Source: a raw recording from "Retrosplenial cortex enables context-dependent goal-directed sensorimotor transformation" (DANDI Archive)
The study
The authors ask how context changes the flow of cortical activity from sensation to movement. Thirsty head-fixed mice get water for licking within 1 s of a 3 ms whisker deflection only while one of two background noises plays (alternating every 20 trials); licking after a 10 ms tone is always rewarded.

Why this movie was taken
It is one of many task recordings, not chosen for what it shows. Widefield fluorescence of the awake left dorsal cortex through the cleared skull; jRGECO1a, brighter means more neuronal population calcium; single cells are not resolved. One dF/F panel (-3.5% black to +7.9% white), relative to each pixel's 25th percentile. Anterior right, lateral up, midline along the bottom; top right corner is outside the brain. 27.8 µm pixels; 200 frames over 29.85 s, each averaging 15 raw 100 Hz frames (0.15 s). Brown noise (whisker rewarded). Whisker deflections at 2.9 s (first lick ~3.6 s, water) and 12.6 s (first lick ~13.1 s, water); no-stimulus trial at 21.9 s, no lick response. Approximate positions (x from left, y from top, %): whisker S1 (36,42), whisker S2 (34,26), auditory (26,18), tongue/jaw S1 (61,41), tongue/jaw M1 (74,52), anterolateral motor (80,66), whisker M1/M2 (70,81), retrosplenial (43,90). No haemodynamic, motion or bleaching correction; blood volume also alters brightness.

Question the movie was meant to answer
Where and when does cortical fluorescence change, if at all, around the whisker deflections, the licking and the no-stimulus trial?

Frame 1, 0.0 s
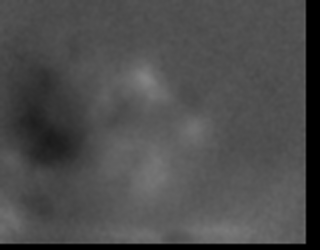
The dorsal cortex of an awake mouse is resting between stimuli here, with most areas near their own low baseline and only patchy ongoing activity. jRGECO1a brightens when calcium enters firing neurons, so each area's signal pools many cells and their processes, with blood volume adding a slower contribution.

From other work, a whisker deflection reaches whisker S1 through brainstem and thalamus, then S2 and whisker motor cortex. Anterolateral motor cortex helps turn such input into licking, while tongue and jaw areas take part in moving and sensing the mouth. Brown noise makes the whisker rewarded in this block, so the experiment asks how that context lets a brief touch recruit the lick pathway.

No deflection has occurred yet. Modest activity lies anterolateral to the whisker S1 position, with fainter patches posteromedial to tongue/jaw S1, in parietal or limb cortex, and along the midline; small spontaneous movements or internal fluctuations could drive these. Posterior cortex, probably visual areas, sits well below its usual level, which may reflect a quiet phase, the tail of earlier activity or a change in blood volume. Whisker S1 and anterolateral motor cortex show no focal activation, so there is no sign yet of a lick being prepared.

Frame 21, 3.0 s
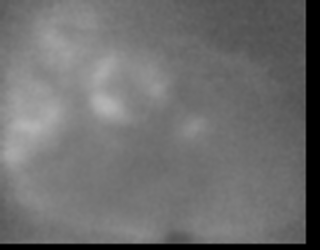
The whisker deflection has just reached cortex: within about 0.1 s, two compact populations light up at the whisker S1 and whisker S2 positions, S1 slightly the stronger (about 4.4% against 4.0%). Synchronous thalamic input probably fires S1, with S2 driven by S1 and its own thalamic input; each frame's averaging is too coarse to order them.

Before the touch, spontaneous activity rose across posterior cortex and around tongue/jaw S1 at 0.5 s, then largely faded by 2.0 s. That rapid rise makes a quiet neuronal phase likelier than slow blood-volume change for the earlier posterior low.

Posterior, probably visual, cortex is also active, but it began to brighten at about 2.7 s, before the deflection, so touch did not start this bout. It strengthens further now, and the region near auditory cortex brightens, over a field-wide rise that could come from arousal, sound from the stimulator or the same spontaneous event. The patches anterior to whisker S1 predate the stimulus too. Whisker motor and anterolateral motor cortex show only diffuse elevation, so no focal motor response is evident, about 0.6 s before the first lick.

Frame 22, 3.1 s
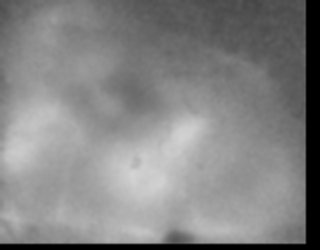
Cortical activity spreads well beyond the whisker map about 0.2 s after the deflection. The whisker S1 and S2 responses have passed their peak, but each still stands near 3% above baseline (S1 from about 4.4 to 3.1%, S2 from 4.0 to 3.0%); they stand out less mainly because their surroundings have risen. A brief synchronous volley followed by indicator decay would give this. A pocket just anterior to whisker S1 dims from about 2.3 to 1.3%, close to its level before the touch, so recruited inhibition is possible but not needed.

Meanwhile, cortex medial to whisker S1 brightens strongly in a broad patch, with a second band running forward to just posteromedial of tongue/jaw S1. These sites probably correspond to trunk and limb somatosensory or adjoining parietal cortex. Postural or limb movement, or a startle, could drive them; spread from the whisker response is also possible. Posterior cortex strengthens further.

Medial and frontal cortex, including whisker motor and anterolateral motor cortex, rises broadly to about 3% or more without a distinct focus. With the first lick still about 0.5 s away, this could be arousal or early action-related activity, but lick preparation cannot be singled out.

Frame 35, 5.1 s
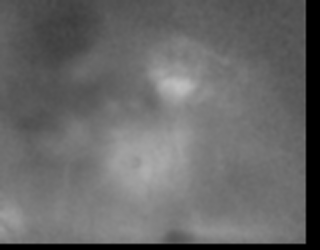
The cortex has passed from detecting the touch to sensing and controlling the mouth and body. A compact population at the edge of tongue/jaw S1 is barely visible at 3.5 s, clear by 3.8 s, just after the first lick at about 3.6 s, and still active at 5.1 s, after weakening near 4.8 s. Its place and timing fit sensory feedback from tongue, jaw and water, though motor-related input could add.

The medial patch and its forward band, probably hindlimb and forelimb S1, fire in two surges: the first peaks at 3.3 s, before that lick, eases by 3.9 s, and a second builds from about 4.1 s, with forelimb cortex strongest at 4.4 to 4.5 s, before both fade from about 5.0 s. Limb or postural movement probably drives them; the first surge may accompany the start of the action and the second the licking or drinking.

Frontal cortex, including tongue/jaw M1 and anterolateral motor cortex, stays diffusely elevated around the lick and subsides gradually, to about half its peak by 4.5 s, without a clear focus. Whisker S1 shows no renewed focal response. Posterior activity fades, and posterolateral cortex near the auditory area falls low, through reduced firing or, increasingly at these delays, blood-volume absorption.

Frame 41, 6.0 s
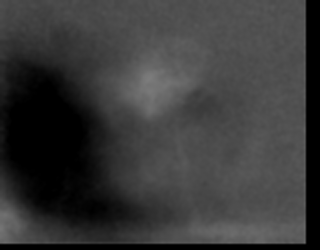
Posterior cortex drops abruptly while the mouth and body activity dies away. Between 5.8 and 6.0 s, the signal across probably visual cortex, with an extension along medial parietal or retrosplenial cortex, falls below the -3.5% floor, while frontal cortex changes little. Its placement fits coordinated quieting of visual areas, perhaps by withdrawal of shared thalamic drive or by inhibition. Blood volume normally changes more slowly. jRGECO1a can be fast enough: in other work its half-decay after visual responses was 110 to 180 ms in Thy1 lines, though nearer 390 ms with viral expression (PMC6181368), and the line used here is not certain. A neuronal pause is therefore the likelier reading, though brief shading of the window could also do this.

Before that, the focus at the edge of tongue/jaw S1 weakens from 5.1 to 5.7 s, and the medial, probably hindlimb patch fades more gradually, consistent with waning oral and body feedback. At 5.8 s a new population lights up just anterior to whisker S1 and spreads by 6.0 s, possibly facial S1 responding to snout or whisker movement. Whisker S1 itself and anterolateral motor cortex show no distinct activation.

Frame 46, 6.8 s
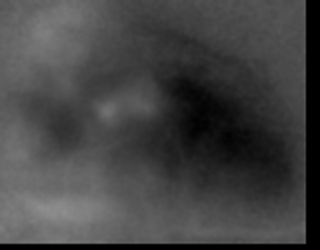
Mouth cortex now falls below its resting level while posterior cortex swings between quiet and active. A band from tongue/jaw S1 through tongue/jaw M1 toward anterolateral motor cortex, faintly low at 6.2 s, deepens to 6.8 s, about 3 s after the first lick. Firing probably declines as licking feedback wanes, but this gradual fall also suits delayed blood-volume absorption.

Probably visual cortex largely recovers at 6.2 s, quiets again from 6.3 to 6.6 s in a more compact core, then rebounds as retrosplenial and posterolateral cortex brighten. Return to the same core weakens the window-shading idea from 6.0 s, and the speed argues against blood volume alone; synchronized population fluctuations are likely.

Small populations also take turns in the barrel region: one just anterior to whisker S1 peaks at 6.6 s, then one near the whisker S1 position at 6.8 s. With no deflection delivered, self-generated whisker or snout movement, or spontaneous firing, could drive them.

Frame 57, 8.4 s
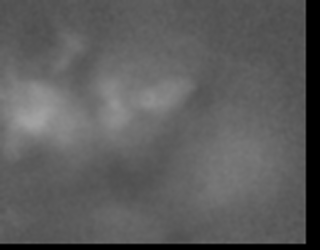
The quiet phase moves from mouth cortex into face and whisker cortex, then ends abruptly in renewed activity. Tongue/jaw M1 and frontal cortex recover from 7.0 to 7.8 s, while a deepening trough settles between tongue/jaw S1 and whisker S1 and takes in whisker S1 itself, which falls to about -3%. Its core passes below the display floor by 7.2 s, lifts briefly at 7.7 s and sinks again at 7.8 s. By 8.1 s it is gone, and at 8.4 s two populations, one near whisker S1 and one in the former core, probably facial S1, exceed baseline.

Recovery within 0.3 s is too fast for ordinary blood-volume change, so a local pause in firing followed by synchronous reactivation is likely; this weakens the haemodynamic reading of the 6.8 s trough. In other work, quiet mice show such slow fluctuations in barrel cortex, but self-generated whisker or face movement could also trigger the rebound.

Probably visual cortex and a streak near auditory cortex brighten too. Around anterolateral motor cortex, a broad, modest rise appears by 8.1 s; without a stimulus, arousal or movement could explain it, and it cannot be read as lick preparation.

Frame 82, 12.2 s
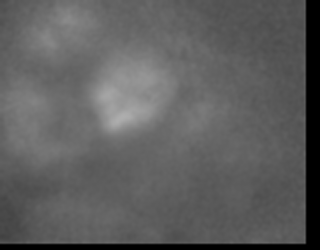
With no stimulus, cortex runs through a series of area-sized bouts of activity. At 9.6 s a band lights up from tongue/jaw S1 toward tongue/jaw M1 while medial limb cortex is low. By 10.2 s limb cortex fires strongly, from the probable hindlimb area to the edge of tongue/jaw S1, then is back near baseline at 10.9 s. This resembles the pattern after the first touch, so it does not need whisker input; a mouth then limb movement could drive it, though none is recorded here. That weakens spread from the whisker response as its cause at 3.1 s.

The population near auditory cortex flares at 9.0 and 11.6 s, perhaps spontaneously or from self-made sound; continuous noise alone would not time such bouts.

From 10.9 s barrel and probable facial cortex becomes active, first anterior to whisker S1, then strongest at whisker S1's posteromedial edge by 12.2 s, probably through self-generated whisking or spontaneous firing. The deflection due at 12.6 s may therefore reach an already active whisker S1. Anterolateral motor cortex shows no focal build-up.

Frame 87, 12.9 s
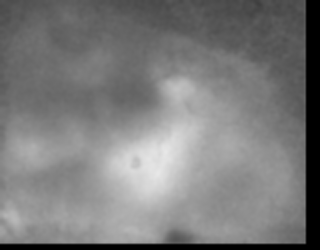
The second whisker deflection sets off much the same rapid sequence as the first. Contrary to my expectation at 12.2 s, ongoing activity has mostly left whisker S1 by then, shrinking to the probable facial core anterior to it. Compact S1 and S2 populations light up at 12.8 s, S1 somewhat brighter, and no longer stand out at 12.9 s, S1 dropping from about 4.4 to 1.7%, more sharply than after the first touch. A dim pocket lies anterior to S1. The repeat supports a brief touch-driven volley; the indicator's own decay could nearly account for the fall, so inhibition is possible but not required.

The probable hindlimb and forelimb band, already rising diffusely at 12.8 s, fires strongly at 12.9 s. Touch followed by this activity in both trials suggests touch-triggered posture, startle or action, though the 10.2 s bout shows it can arise alone. A new focus at the posterolateral edge of tongue/jaw S1 precedes the first lick, at about 13.1 s, so lick contact alone cannot explain it; early jaw or face movement, or motor-related input, could.

Frontal cortex, including tongue/jaw M1, anterolateral motor and whisker motor areas, rises broadly, fitting lick preparation or general arousal, which these frames cannot separate.

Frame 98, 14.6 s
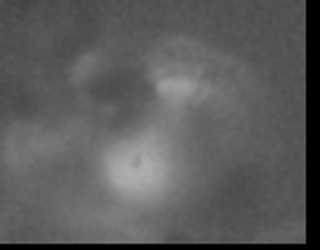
After the first lick, at about 13.1 s, cortex sustains its mouth activity and launches a second, larger bout in limb areas. The probable hindlimb and forelimb band dims by 13.2 s, rebuilds from 13.5 s, and at 14.0 s exceeds the display ceiling as it extends forward toward tongue/jaw S1. It then contracts to its hindlimb core at 14.3 s and weakens sharply by 14.6 s. Two surges suggest that body movement during licking and drinking adds to the touch-linked response; reward arousal could contribute.

The population at the edge of tongue/jaw S1 stays active throughout, without a clear step at the lick, fitting sustained oral feedback combined with motor-related input. A narrow population between auditory cortex and S2 peaks near 14.0 s, perhaps from lick sounds or face movement, while whisker S1 shows no renewed focal response.

Frontal cortex falls back by 14.6 s without a distinct anterolateral motor focus. The widespread dip near 13.2 s and fast final drop may include blood-volume or motion effects.

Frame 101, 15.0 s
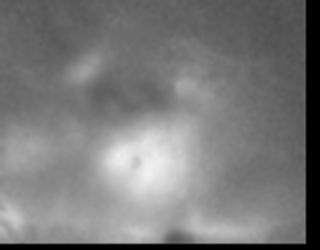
Cortex launches a third limb-area bout about 1.9 s after the first lick, while its mouth activity breaks away from it. The probable hindlimb population regains strength from 14.7 s, then surges between 14.8 and 15.0 s, spreading forward into probable forelimb cortex. Meanwhile the population at the edge of tongue/jaw S1 drops sharply at 14.7 s and only a smaller anterior focus returns. This split favours body movement or postural adjustment, with returning limb sensation, over a shared lick drive, though no body recording confirms it.

Retrosplenial and medial frontal cortex brighten along the midline in step with the limb bout. In other work, such medial activity accompanies locomotion and arousal, but the paired bright and dark edges here could also come from brain or vessel displacement.

The narrow population between auditory cortex and S2 strengthens again, while the cortex around whisker S1 stays comparatively quiet. Lateral frontal cortex rises only diffusely, without an anterolateral motor focus.

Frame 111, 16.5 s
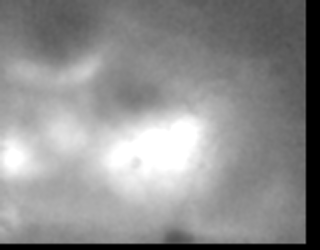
Cortex completes one limb-area bout and launches another of similar or slightly greater strength, now joined by visual cortex, about 3.9 s after the deflection. The probable hindlimb and forelimb population eases slightly at 15.3 s, climbs to its peak, near the display ceiling, at 15.6 s, fades by 16.1 s, then surges between 16.2 and 16.5 s past the ceiling, reaching the posteromedial edge of tongue/jaw S1. Renewed body or forelimb movement, with returning sensation, probably drives this; touch is too remote to be the direct cause.

Probably visual cortex forms a posterior patch by 16.1 s and, at 16.5 s, a compact intense focus with a weaker partner anterolateral to it. These could be linked primary and higher visual areas, excited by arousal, movement or a visual input.

Posterolateral to auditory cortex a small zone lies just below baseline from 15.8 s, lowest near 16.2 s, then stands out beside a brightening medial rim, suggesting inactive cortex next to active neurons rather than deep suppression.

The midline dims at 15.3 s and brightens again with the limb peak at 15.6 s, so medial cortex may partly share the limb drive, though displacement could exaggerate the swings. Anterolateral motor cortex shows no focus.

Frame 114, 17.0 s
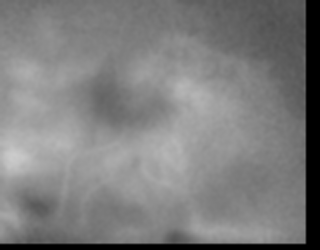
Cortex ends the large limb-area bout, and activity is handed weakly toward the mouth area. The probable hindlimb and forelimb population, still past the display ceiling at 16.6 s, loses its strength by 16.8 s and has almost merged with its surroundings by 17.0 s. That pace is plausible for jRGECO1a calcium clearing after firing stops, as a movement and its sensory feedback end, though rising blood volume may hasten the fall. Fine vessel outlines now emerging support some vascular or displacement contribution.

Probably visual cortex fades more slowly, keeping a weak focus, so its drive is not simply the limb signal. The posterolateral trough and its active rim dissolve together.

Whisker S1 loses its diffuse share of the bout, falling from about 3.7% at 16.6 s to 1.4% at 17.0 s, so it joins the cortex just anterior in a wider zone that is low relative to active neighbours but still above baseline. Beside it, a modest patch brightens at the lateral edge of tongue/jaw S1, possibly mouth or face movement. Anterolateral motor cortex shows no focus.

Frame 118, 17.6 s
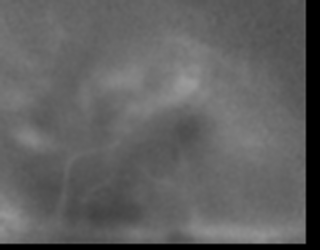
Cortex shifts from limb and visual activity toward face and mouth cortex as its overall activity subsides. The population at the lateral edge of tongue/jaw S1 extends back by 17.1 to 17.4 s into the probable facial core, refilling much of the low zone there; by 17.6 s a second patch lights up between whisker S1 and S2, while whisker S1's centre stays dim. With no deflection, self-generated mouth, snout or whisker movement could drive this, as could spontaneous firing.

Probable forelimb cortex beside tongue/jaw S1 sinks to about baseline within 0.6 s, and cortex near retrosplenial dims from 17.2 s. Firing has probably stopped after the earlier bout, with calcium clearing and perhaps delayed blood volume contributing.

Probably visual cortex quiets around a shrinking focus that moves anterolaterally by 17.6 s, perhaps because a neighbouring visual area outlasts the first. Frontal cortex fades broadly, leaving only a weak patch between tongue/jaw M1 and anterolateral motor cortex; the steady midline strip may be vascular.

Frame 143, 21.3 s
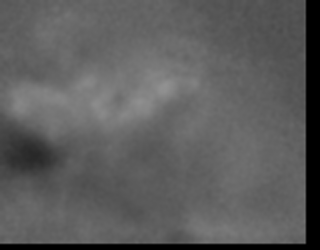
Activity drops out of posterior cortex and sweeps back through it, then shifts to limb and finally face and whisker cortex, with no touch delivered. Probably visual cortex falls abruptly at 17.7 s and rebounds within 0.15 s, a local pause too brief for ordinary blood-volume change. From 18.1 s it builds to a strong, broad plateau at 18.3 to 18.8 s, with weaker populations near retrosplenial and auditory cortex; arousal or visual input could drive it. Most of the cortex is quieter by 19.5 s.

A quiet zone then forms in lateral, probably visual cortex by 20.0 s. By 20.7 s that site is active again while its medial neighbour goes quiet, more deeply by 21.0 s and still at 21.3 s. This shift favours local changes in firing over blood volume alone, though delayed absorption after the earlier peak may add.

Meanwhile the probable hindlimb and forelimb band fires a brief bout that peaks at 20.3 s and is mostly over by 20.6 s, about as strong as the 10.2 s bout. It again arises without touch, probably with body movement.

At 21.3 s an active belt curves around whisker S1 into probable facial S1, leaving a dim pocket at S1's centre. Unlike the compact touch responses, it fits self-generated whisking or spontaneous firing. Anterolateral motor cortex shows no focus before the no-stimulus trial.

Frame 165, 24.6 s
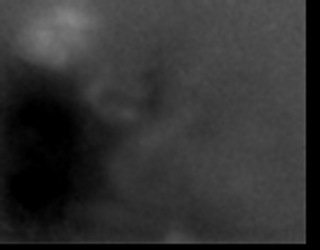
With no touch, cortex goes through the no-stimulus trial on self-generated activity and shows no lick-type sequence. The probable hindlimb and forelimb band fires from 21.6 s and peaks at about 21.8 s, just before the trial at 21.9 s, so the trial did not trigger it. As it fades at 21.9 s, a compact population lights up near whisker S1, without a compact S2 partner. By 22.4 s both have faded, leaving a focus in probable facial S1. Whisking or body movement could drive this. Limb activity with no lick response supports a link to movement rather than licking itself. Tongue/jaw and anterolateral motor cortex show no sustained focus and frontal cortex gradually dims, so lick preparation is not evident.

Probably visual cortex is active from 22.4 s, drops out briefly at 22.8 s, is strongest near 23.4 s and stays active until 24.3 s, then plunges below the display floor by 24.6 s, extending toward retrosplenial cortex and whisker S1. Meanwhile cortex near the auditory position switches from low at 24.0 s to strongly active at 24.3 s and stays bright. These opposite changes argue against uniform window shading. Synchronized quieting of visual cortex is likely, with calcium clearing and perhaps blood volume deepening the fall.

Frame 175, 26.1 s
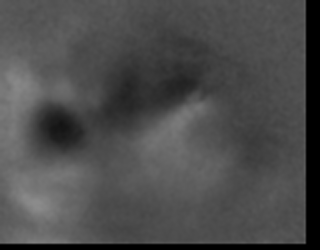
Visual cortex now switches repeatedly between quiet and active, while a brief bout crosses whisker and face cortex. Probably visual cortex partly recovers by 24.8 s, deepens around a persistent low core to 25.1 s, then plunges widely below the floor three times, at 25.2, 25.5 to 25.7 and 26.0 s. Between plunges it shrinks back at 25.4 s as its medial neighbour brightens and mostly recovers at 25.8 s, and at 26.1 s it rebounds around a small remaining core. Such reversals favour synchronized pauses and rebounds over blood volume. Their spacing, 0.3 to 0.5 s, is near the slow rhythms seen in visual cortex of awake mice, where 5-Hz bouts arise spontaneously and include retrosplenial cortex (PMC12894671), but 0.15 s averaging is too coarse to fix a frequency; motion or another artefact may contribute.

With no touch, a spot near whisker S1 appears at 25.4 s, gains an anterior partner in probable facial S1 by 25.6 s, then one at tongue/jaw S1 by 25.8 s. This forward order could reflect a face movement or spreading spontaneous activity. By 26.1 s the first two sites are low, probably from reduced firing, perhaps through inhibition.

Probable limb cortex is modestly active at 25.1 s and again at 26.1 s, edged by a band reaching tongue/jaw S1. Cortex near auditory fades, and anterolateral motor cortex shows no focus.

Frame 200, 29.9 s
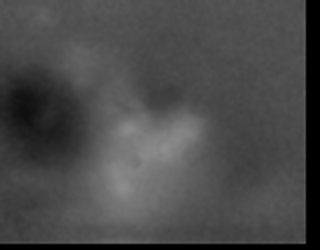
The recording ends with cortex still making area-sized bouts and pauses without touch. The probable facial trough spreads toward tongue/jaw S1, lies below the display floor from 26.9 to 27.2 s and at 27.2 s reaches through tongue/jaw M1 toward anterolateral motor cortex, with no lick recorded. It shrinks at 27.3 s and by 27.6 s has turned into a strong facial flare of about 5%, gone again by 27.9 s. Meanwhile, probably visual cortex, low at 27.0 s, rebounds at 27.2 s and peaks near 27.5 s, then falls into a broad pause at 29.0 s that persists, unevenly, at 29.9 s. These swings favour local synchronized changes in firing, with blood volume possibly deepening the lows.

A compact population just posterior to tongue/jaw S1 fires at 28.7 s, followed at 28.8 s by a brief limb-area bout and at 29.3 s by weak spots near whisker S1 and lateral to tongue/jaw S1, perhaps with face and body movement. By 29.9 s probable hindlimb and forelimb cortex is active again, so this pattern does not require touch.

Across the movie, paired compact S1 and S2 activation is clearest just after the two deflections. Limb bouts are not specific to touch or licking, mouth activity accompanies licking but also occurs without it, and anterolateral motor cortex never shows a distinct focus.

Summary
Whisker S1 and S2 receive touch input, while mouth, limb and frontal areas take part in acting and sensing its consequences. Calcium-driven jRGECO1a brightening shows these populations switching on and off over patchy ongoing activity. Each deflection evoked a compact S1 and S2 response (3.0 and 12.8 s) that faded over about 0.4 s the first time and lost its contrast within one frame the second, as probable hindlimb and forelimb cortex fired. A focus at the edge of tongue/jaw S1 was clear by 3.8 s and at 12.9 s, and lasted through early licking. Limb cortex fired in two surges after the first touch (3.3 and about 4.3 s) and in further bouts after the second lick, peaking near 14.0, 15.6 and 16.5 s, probably with body movement. Similar or weaker bouts arose without touch at 10.2, 20.3, 21.8 and 29.9 s. Facial and whisker cortex also activated spontaneously. Probably visual cortex alternated between activity and deep quiet (6.0, 24.6, 25.2 to 26.0 and 29.0 s), suggesting synchronized changes in firing, with possible blood-volume or motion contributions.

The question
The movie answers this partly. Touch-locked activation is clear: paired S1 and S2 foci appear at 3.0 and 12.8 s and are not matched elsewhere. Limb cortex follows at 3.1 and 12.9 s, but its bouts also occur without touch. Posterior brightening at 3.0 s began before the deflection. Licking accompanies activity at the edge of tongue/jaw S1 (3.8 to 5.1 s, 12.9 to 14.6 s); the second onset precedes the recorded lick, so it is not purely lick feedback. Frontal cortex rises only broadly, without an anterolateral motor focus. Around the no-stimulus trial, limb cortex fires just before 21.9 s and a spot near whisker S1 lights up at 21.9 s, but no compact S2 partner or lick-type sequence follows. In another recording of this mouse, limb and mouth areas also rose around an unrewarded lick on a no-stimulus trial, so neither touch nor water is required. Two touches, both licked, in one context cannot separate touch, decision and movement, or show a context effect.

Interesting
1. Probably visual cortex plunges and rebounds within fractions of a second (6.0 to 6.8 s, 24.3 to 26.1 s). Neurons there may pause together through inhibition or lost thalamic drive, perhaps as a slow rhythm like that seen in other awake mice (PMC12894671). I am fairly sure this is partly neuronal: jRGECO1a half-decay can be as short as 110 to 180 ms (PMC6181368), and a calcium-insensitive recording from another mouse lacked regional swings of this size. Faster frames, calcium-independent reflectance imaging, pupil tracking and local electrodes would test it.

2. Limb cortex fires repeatedly after the second lick, and continues at 15.0 s when the mouth focus has shrunk. Posture or limb movement may have its own rhythm during drinking. I am fairly sure the two areas dissociate, but unsure why. Paw and body video, or limb EMG, aligned to these bouts would test it.

3. A dim pocket appears anterior to whisker S1 as the touch response fades (3.1 and 12.9 s). It only returns to about its pre-touch level the first time and slightly below it the second, so touch may recruit inhibition in neighbouring barrel or facial cortex, or earlier activity there may simply end. My confidence is low with two trials. Averaging many deflections, including misses, and recording or silencing inhibitory neurons would test it.

